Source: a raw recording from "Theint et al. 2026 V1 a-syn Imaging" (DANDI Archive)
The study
Lewy body dementias involve alpha-synuclein aggregates in cortical neurons and impaired visual perception. The authors inject primary visual cortex (V1) of Thy1-jRGECO1a mice with alpha-synuclein pre-formed fibrils, which seed aggregates, or a control solution, then image the awake mice through a cranial window over the following months.

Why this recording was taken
It is one of many, not chosen for its content. Mouse 594, awake and head-fixed, is viewing gratings 2 months after injection; the file does not say which injection. Two-photon imaging of upper V1 shows jRGECO1a, a red calcium indicator that brightens in neurons and their processes when they fire; it does not report aggregates. Left: fluorescence. Right: the same field as dF/F above each pixel's 30th percentile in this clip, black 0% to white +67%; faint flickering grain is photon noise. By protocol, gratings in one of 8 directions last 1 s with 3 s gray between; onsets and directions are not in the file. Excerpt of 600 of 1500 raw frames (10 Hz), 4 averaged per frame: 150 frames, 0-59.6 s, 1.1 µm pixels. Rigidly aligned and smoothed; motion in depth and bleaching are uncorrected.
Question the recordings were meant to answer: does cortical alpha-synuclein pathology affect spontaneous and visually evoked neuronal activity, and how?

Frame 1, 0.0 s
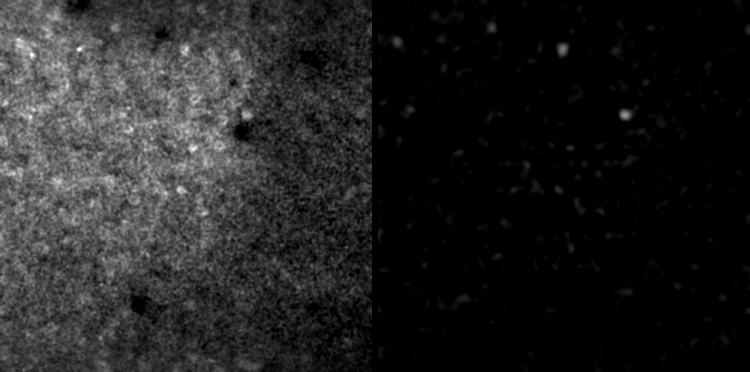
This is a patch of upper visual cortex in an awake mouse, where the Thy1 promoter drives jRGECO1a mainly in excitatory pyramidal neurons. When such a neuron spikes, voltage-gated channels admit calcium, which binds the indicator and brightens it within a fraction of a second; the signal then fades as calcium is pumped out. In mouse V1 generally, neighbouring cells prefer different grating directions, so a stimulus should recruit a scattered, sparse set of cells on top of spontaneous and arousal-linked firing. The experiment asks whether seeded alpha-synuclein aggregates, which could disturb synapses and excitability, change that activity. Neither the aggregates nor this animal's injection can be read from the image.

The resting fluorescence comes from a dense felt of dendrites and axons with small, brighter cell bodies among them. The round dark gaps are probably blood vessels, which lack indicator. One side of the field is dimmer, so quiet there may partly mean poor detection.

At this moment the network is mostly quiet. Two compact, soma-sized spots stand clearly above baseline, one beside a vessel-like gap, and both match bright cells in the fluorescence, so these neurons have probably fired recently. A few fainter spots are uncertain, and the neuropil shows no coordinated rise. Whether a grating is on is unknown.

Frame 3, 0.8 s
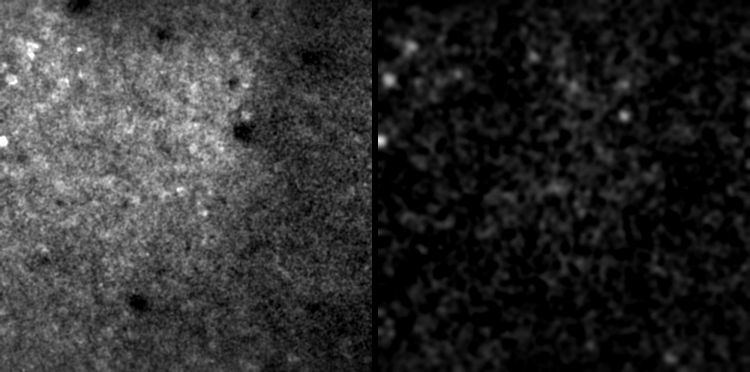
The network moves from a lull into a scattered bout of firing. By 0.4 s the upper of the two earlier cells has dropped to near baseline, as expected once spiking stops and calcium is cleared. The vessel-side neuron stays lit, dipping to about 26% dF/F at 0.4 s and climbing back to about 40% at 0.8 s. In V1 of Thy1-jRGECO1a mice the signal halves within about 0.11-0.18 s of the last response (PMC6181368), so this neuron must have fired again rather than decayed slowly from an earlier burst.

Between 0.4 and 0.8 s, two neurons near the brighter edge of the field rise steeply, and both appear as bright, compact somata in the fluorescence. Several nearby cells rise more weakly. Most other somata stay unremarkable, so recruitment is sparse.

Over the same 0.4 s, a weak, mottled rise spreads through the neuropil across most of the field, perhaps because many axons and dendrites received shared input. A grating onset could cause this, but so could arousal or running. A small shift in depth could also raise the whole field, so the discrete somata are the firmer evidence of firing.

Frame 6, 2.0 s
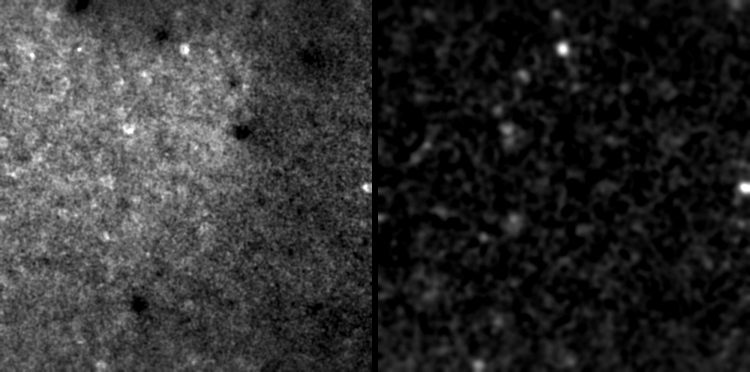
The first bout ends and a second begins in different neurons, so activity passes between sparse groups rather than persisting in one. By 1.2 s the cells near the brighter edge are fading and the vessel-side neuron has dropped to about 11%, a fall that fits the fast clearance of jRGECO1a in Thy1 mice once firing stops.

At 1.6 s two neurons in the brighter half and one at the opposite edge light up while the neuropil rises by about 10% across nearly the whole field. By 2.0 s the neuropil has fallen back and the first two somata are fading, but the edge neuron is brighter still. The neuron high in the field that was lit at the very start has fired again, more strongly than before. These staggered signals, with one cell returning in exactly the same place, indicate cell-specific spiking. The brief neuropil rise is probably shared synaptic input, from a grating or arousal; without stimulus times, I cannot tell which.

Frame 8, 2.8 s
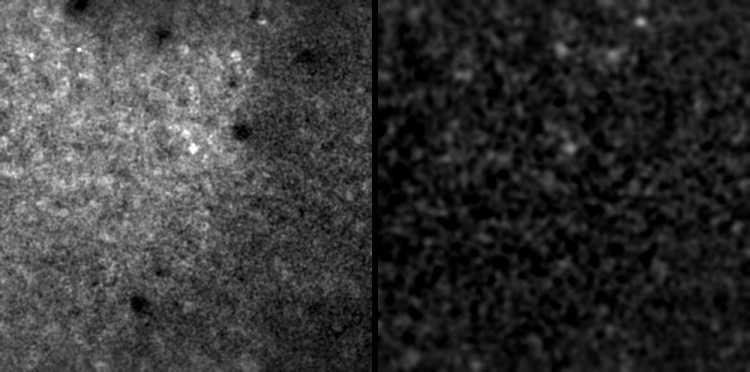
The firing shifts to a partly new set of neurons, then most of it clears within 0.4 s. At 2.4 s the edge neuron has lost more than half its signal, the neuron high in the field is still strongly lit, and two more have risen: one in the brighter half and one at the lower margin. By 2.8 s those two are down to about a fifth of their peak, while the high cell keeps about 40%.

Such quick losses are normal for this animal line: in V1 of Thy1-jRGECO1a mice the signal halves in about 0.11-0.18 s after the last response (PMC6181368), so a neuron that stops firing should lose most of its signal between these frames. Meanwhile other somata brighten moderately, including one near the central vessel-like gap that reaches about 36%. It is bright at rest, so even this modest rise makes it conspicuous in the fluorescence. The resting pattern of cells stays the same throughout, which gives no sign that the tissue moved out of the imaging plane. The neuropil stays raised by about 6-8% while the lit cells change, so shared input and individual firing follow different courses.

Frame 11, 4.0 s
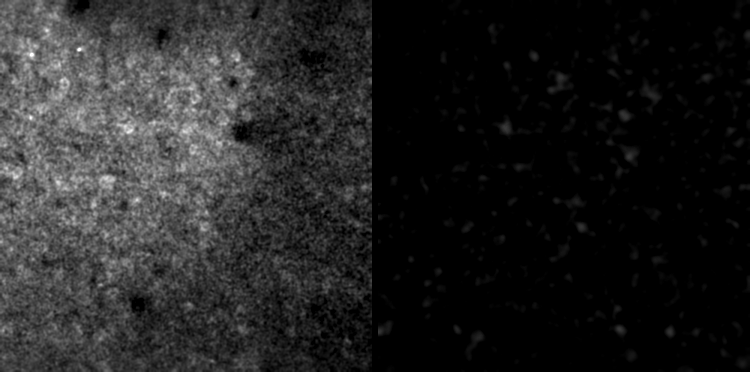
The network shows no clear new shared bout, and the population signal sinks nearly to the low level of the first 0.4 s. The neuropil weakens from 2.8 to 3.6 s, then drops across almost the whole field by 4.0 s, where most pixels are at or below their baseline. Less input to axons and dendrites would lower calcium this way, although the movie does not show what caused the drop.

A few neurons fire briefly on the way down. The soma near the central vessel-like gap falls from about 36% at 2.8 s to 11% at 3.2 s, returns to about 27% in the same place at 3.6 s and is gone again at 4.0 s, which fits two short episodes of spiking read by a fast indicator. The vessel-side neuron from the opening seconds and one soma in the brighter half also light at 3.6 s and are nearly clear by 4.0 s. At 4.0 s ring-like somata stand out, probably cells at rest whose nuclei hold little indicator; they are in their usual places, so the loss of signal looks like dimmer surroundings rather than a change of focal plane.

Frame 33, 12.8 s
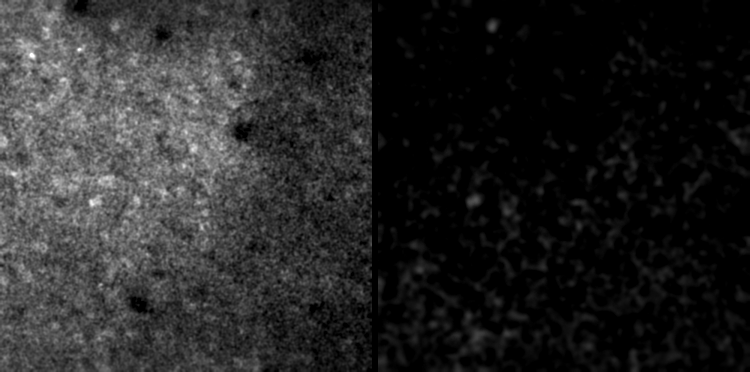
The network has passed through several bouts of firing and returned to a low state deeper than that at 4.0 s. At 4.8 to 5.2 s three neurons dominate, among them the vessel-side cell and the cell high in the field, so these two fire repeatedly. The largest shared event comes at 6.8 s, when the neuropil jumps within one 0.4 s step to about 13% and a scattered ensemble lights, including cells in the corner and upper part of the brighter half and one near the central gap. The neuropil falls back by 7.2 s while several of these somata stay lit.

Sparse neurons then take turns. One soma in the brighter half stays strongly lit from 8.8 to 9.2 s, then two others dominate at 9.6 s, and all three are near baseline by 10.4 s. Another cell brightens progressively from 10.4 to 11.2 s, which fits calcium building up over repeated spikes.

The neuropil holds at 6 to 8% from 9.2 to 10.8 s, then collapses until 12.4 s, taking the fluorescence about 13% below baseline. Resting somata keep their pattern and contrast during this fall, so they remain in focus; reduced ongoing input is possible, but the cause is not visible. At 12.8 s the signal is returning weakly, mainly in the lower half.

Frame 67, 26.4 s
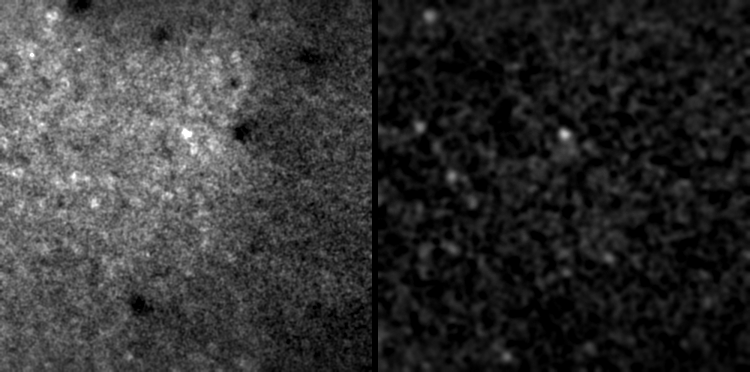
The local network goes through three shared rises and falls, and a few neurons are lit again as the neuropil begins to recover. The neuropil peaks near 14% at 14.8 s, 16% at 18.8 to 19.2 s and 9.5% at 22.4 to 22.8 s, so the peaks are about 4 s apart, like the gratings. A different ensemble leads each: one upper neuron of the brighter half at 14.8 s, and a strong pair, one of them beside the central vessel-like gap, at 18.8 to 19.2 s. That makes visually evoked input more likely than irregular arousal. After the second peak the whole field sinks about 10% below baseline by 20.8 s; after the third it declines gradually over 2 to 3 s.

Neurons also fire outside these rises. Beside the central gap, one cell is lit at 22.8 to 23.2 s, falls away, then lights again from 25.6 to 26.4 s; its neighbour rises at 24.8 s, peaks at 25.2 s and is fading at 25.6 s. Both are active while the neuropil is low, so they follow their own schedule. Another soma climbs from 23.6 to 24.0 s and is gone by 24.4 s, which fits jRGECO1a in Thy1 mice, where the signal halves in about 0.11-0.18 s (PMC6181368).

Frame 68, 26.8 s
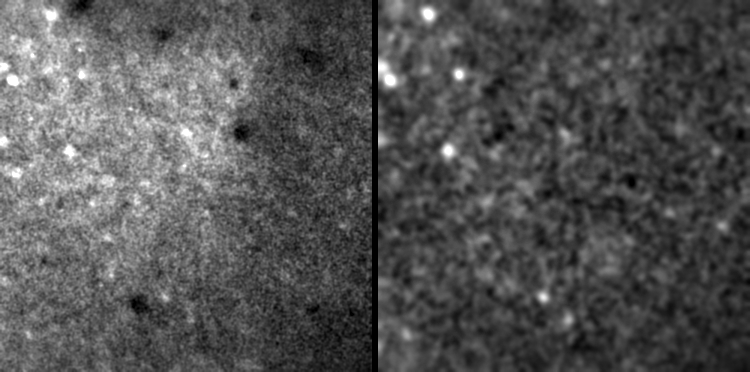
The network switches from its low state into a shared bout of firing. Within 0.4 s the neuropil rises from about 5 to 17% across nearly the whole field, the strongest rise so far, and several neurons, clustered mainly in the brighter half, light up strongly from near baseline, each matching a bright soma in the fluorescence. A neuron at the upper margin, already modestly lit at 26.4 s, climbs further in place, which fits calcium building up as spiking continues. Two weaker cells appear near the lower vessel-like gap, so recruitment remains sparse.

The neuropil stood high at 14.8, 18.8 and 22.8 s, so this return at 26.8 s continues a series spaced by 4 s. That is the interval between gratings, and it makes a visually evoked response the best explanation even though the onset times are missing.

Not every cell joins: the neuron beside the central vessel-like gap stands out less than it did at 26.4 s, and two lit cells in the brighter half drop to near baseline. Neurons tuned to other directions, or firing spontaneously just before the stimulus, would behave this way, and the indicator clears fast enough to show it.

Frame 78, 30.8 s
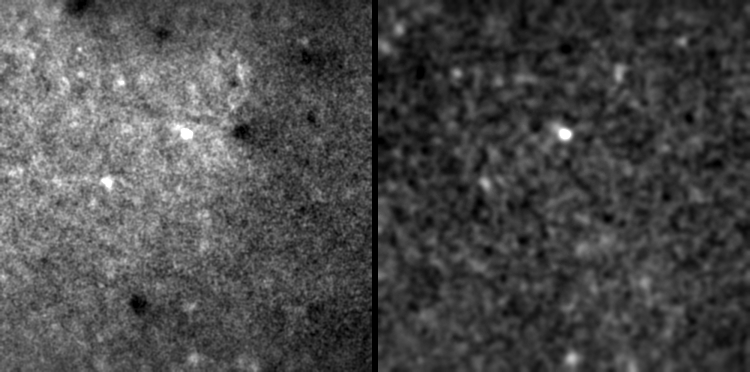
The local network completes another cycle, falling quiet after the shared bout and then rising again with fewer neurons involved. The neuropil declines stepwise from 26.8 s, is lowest around 29.6 s, begins to recover at 30.0 s and reaches about 14% across most of the field at 30.8 s. This is the next peak at 4 s spacing after 18.8, 22.8 and 26.8 s, as expected if each grating drives the local circuit.

The ensemble of 26.8 s stays bright at 27.2 s and mostly weakens by 27.6 s, although the upper-margin neuron is still strongly lit then. The neuron beside the central vessel-like gap joins that bout late, being brightest at 27.2 s, and lights again from 30.4 s to dominate the new rise, with another soma weakly raised. The rest of the earlier ensemble is weak or silent at 30.8 s. Different direction preferences would explain this: one cell responding at both times, most at only one. Single neurons also fire between the shared rises, the clearest a brief event in the brighter half at 28.4 s.

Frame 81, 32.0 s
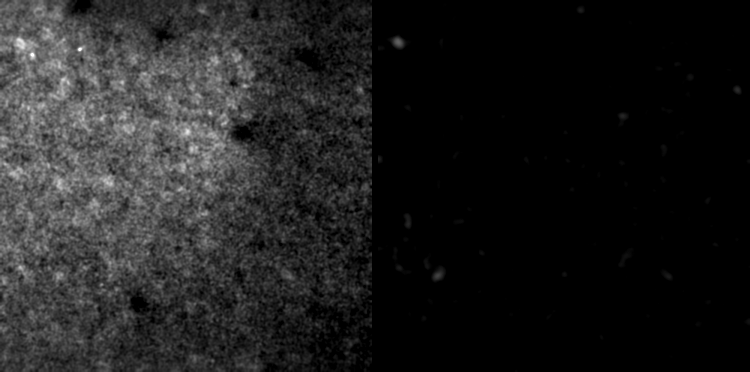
The shared rise ends within about 1.2 s, and the local network's signal falls to one of its lowest levels so far. The neuropil drops at every step from 30.8 s, and by 32.0 s nearly all of the field is at or below baseline. Waning input and calcium clearance can explain the start, but this fall is faster and deeper than those after 22.8 and 26.8 s and undershoots baseline, as at 12.4 and 20.8 s. Ring-like somata become easier to see at 32.0 s, yet they are the same cells in the same places. They probably stand out because the diffuse signal around them has dimmed, so this is not evidence that the tissue moved. Withdrawal of ongoing input is possible; the movie does not show the cause.

The neuron beside the central vessel-like gap stays strongly lit through 31.2 s while the neuropil is already falling, so its firing probably outlasted the shared input. It is weak at 31.6 s and near baseline at 32.0 s. A neuron at the lower margin fades in parallel. Two somata near the brighter edge light only at 31.6 s, a brief event that this fast indicator can follow, so they probably fired as the rest fell quiet.

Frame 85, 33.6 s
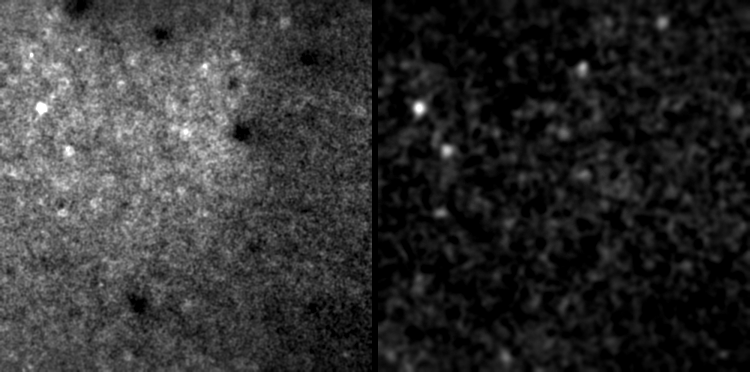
The local network leaves its low state, and a sparse group of neurons starts firing in sequence. The signal bottoms out at 32.4 s with almost no cell above baseline. One soma in the brighter half lights at 32.8 s, before any broad rise, then fades as several neighbours light at 33.2 s. By 33.6 s one of these has climbed further in place and another is still lit though dimmer, which fits calcium building up and clearing in firing cells. The strongest soma appears only at 33.6 s, while two others are lost within 0.4 s, as expected of neurons that fire briefly and carry a fast indicator.

The neuropil returns weakly from 32.8 s and reaches only about 4 to 5% by 33.6 s, roughly a third of the 14 to 17% at 26.8 and 30.8 s. It climbs from a trough about 12% below baseline, so it looks like a return to the ordinary level rather than another grating response, and it does not count against the 4 s spacing of the peaks. Ring-like somata fade again as the diffuse signal around them comes back. Because these neurons fire before any strong shared rise, their activity is probably spontaneous.

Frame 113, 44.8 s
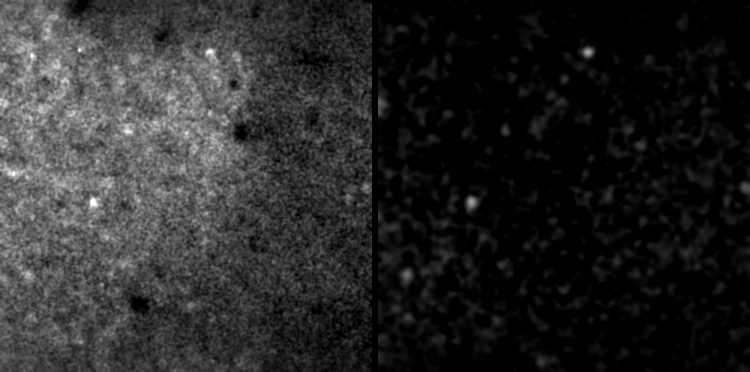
The network gives three further shared responses, weaker than at 26.8 s, and ends in a low state with isolated neurons active. The neuropil peaks at 34.4 s (about 8%), 38.8 s (about 10%) and 42.8 s (about 5%), so the 4 s series continues with smaller amplitude. The response at 38.8 s recruits much the same ensemble as the one at 6.8 s, 32 s earlier: five of the six strongest neurons are shared. Eight directions at 4 s each fill 32 s, so the same grating direction has probably come round again and driven the same tuned cells.

Between these responses neurons fire singly. At 40.8 s a soma at the brighter edge is strongly lit. One soma in the lower part of the brighter half climbs from 42.8 to 43.2 s while the neuropil falls. At 44.4 s two adjacent neurons are weakly raised; one had been strongly lit at 41.6 s and is lost by 44.8 s, while its neighbour persists.

Fine detail of the resting cells weakens slightly from 40 to 43 s and is back by 44.4 s, so a small focus change may add to the weak signals then. Baseline fluorescence falls only about 3% between the first and middle thirds of the clip, so bleaching is a minor factor.

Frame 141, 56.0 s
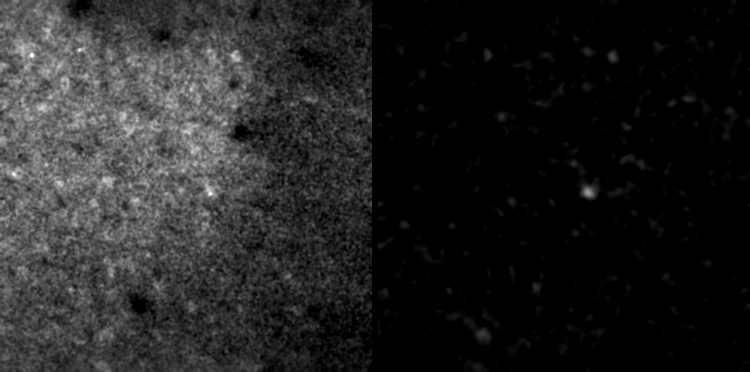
The local network gives three more shared responses and is back in a low state, where one neuron below the central vessel-like gap has just lit. The neuropil peaks at 46.8 s (about 10%), 50.4 to 50.8 s (about 11%) and 54.4 s (about 11%), each roughly 4 s after the last. The 46.8 s response is led by the same upper neuron as at 14.8 s. At 50.4 to 51.6 s the same strong pair lights as at 18.8 to 19.6 s, one in the middle of the brighter half and one beside the central gap. Both matches are 32 s apart, the time eight directions would take, which is good evidence that these neurons are visually driven and tuned. After 54.4 s the field sinks about 8% below baseline by 55.6 s, from a cause that the movie does not show.

Neurons also fire outside the responses. One soma, strong at 52.4 s, fades through 52.8 s and is gone by 53.6 s, and its stepwise loss suggests that firing tapered off. Another, beside the upper vessel-like gap, climbs from 54.8 to 55.6 s while the neuropil falls and is nearly gone by 56.0 s. That fits this indicator's quick decay in Thy1 mice, half in about 0.11-0.18 s (PMC6181368).

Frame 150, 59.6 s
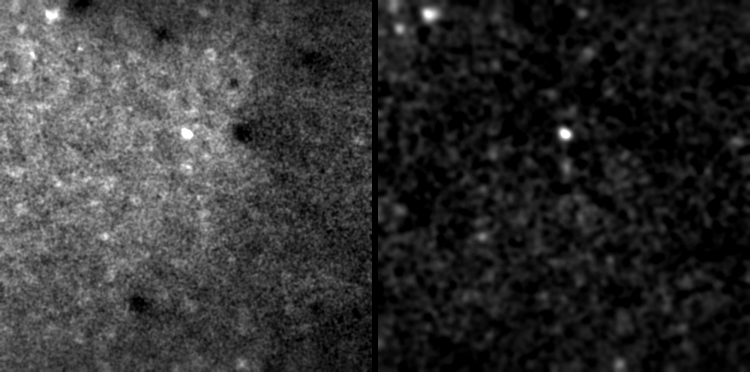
The local network passes through a weak shared rise, goes quiet, then gives one more response at its expected time. At 56.8 s the neuropil returns, mainly in the lower half, with several scattered somata. The cells at the lower margin and at the edge of the dimmer half weaken from 57.2 s, the edge cell nearly gone and the margin cell about halved by 57.6 s.

At 58.8 s the neuropil jumps to about 9% and a cluster of neurons lights in the upper part and edge of the brighter half. This is 4 s after the previous response and 32 s after the bout at 26.8 s, and four of the six strongest neurons are the same. The recurrence is strong evidence for direction-tuned visual responses. One of these cells, at the upper margin, is already lit at 58.4 s and stays bright through 59.6 s, so it spikes for longer than the others. Another neuron, near the central vessel-like gap, climbs in place from weak to very bright between 59.2 and 59.6 s; it was also late to join at 27.2 s.

The rise at 56.8 s is off the series and probably reflects spontaneous or arousal-linked input. Without the injection identity, this clip cannot show whether alpha-synuclein altered this activity.

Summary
Upper V1 neurons fire sparsely on top of a neuropil signal that rises about every 4 s. Spiking brightens jRGECO1a in their somata, while the neuropil pools calcium from many axons and dendrites. From 6.8 s to 58.8 s the field peaks within about 0.4 s of every 4 s step (strongest at 14.8, 18.8, 26.8 and 30.8 s, 14-17%), far more regularly than chance. Each peak recruits its own small ensemble, and the ensembles recur 32 s later: the cells of 6.8 s at 38.8 s, of 18.8 s at 50.8 s, of 26.8 s at 58.8 s. Eight directions at 4 s each take 32 s, so these are almost certainly direction-dependent visual responses, with the order of directions repeating.

Between responses single neurons fire on their own schedule (25.2, 33.6, 40.8, 55.6 s), and off-phase rises occur (1.6, 13.2, 56.8 s). Somata often lose most of their signal in 0.4 s. That is expected, because jRGECO1a halves in about 0.11-0.18 s in Thy1 mice (PMC6181368), and it need not mean movement. Field-wide losses below baseline at 0.4, 4.0, 12.4, 20.8, 32.4, 35.2 and 55.6 s leave the pattern of resting cells unchanged, so they are not clearly focus changes; their cause is unknown. Fine detail weakens slightly at 40-43 s.

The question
This movie does not answer whether alpha-synuclein pathology alters V1 activity: it shows one mouse at one time, with unknown injection and no visible aggregates. It does show that visually evoked activity is present and selective in this animal 2 months after injection, alongside spontaneous firing. Two recordings of the same mouse before a black screen, at 5 and 6 months, show neither the 4 s rhythm nor the 32 s recurrence, and another mouse viewing gratings at 2 months shows both, which supports a visual origin. Seeded pathology elsewhere has a measured effect: nine months after striatal fibril injection, layer 2/3 neurons of somatosensory cortex were more active spontaneously and more synchronous (PMC8643497). An answer here needs stimulus-aligned responses, event rates, synchrony and tuning in fibril- and control-injected mice, preferably before and after injection.

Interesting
1. The stimulus schedule can be read from the tissue. Population patterns in the 0.8 s after each field peak correlate at 0.38 with those 32 s later (all seven pairs positive, p<0.001 by shuffling), while patterns from the quiet part of the cycle do not repeat. Ensembles 12 and 20 s apart also share some cells, more than at other spacings, which suggests related directions driving overlapping cells. High confidence for the recurrence, low for the order; test against the stimulus log.

2. Somata and neuropil dissociate. The neuron in the middle of the brighter half that leads at 18.8 and 50.8 s stays quiet during the largest neuropil rise at 26.8 s, yet fires at 37.2 and 41.6 s over little neuropil. This fits shared, broadly tuned input to the neuropil and selective firing in each soma; in mouse V1 generally, neuropil answers gratings more reliably than somata do (PMC5519560). Test with neuropil-subtracted tuning curves.

3. Deep field-wide losses are not tied to gratings. Losses of similar depth (10-13% below baseline) occur in the same mouse before a black screen. Changes of brain state, blood volume or optical path could cause them; test with running and pupil records and a calcium-insensitive fluorophore.

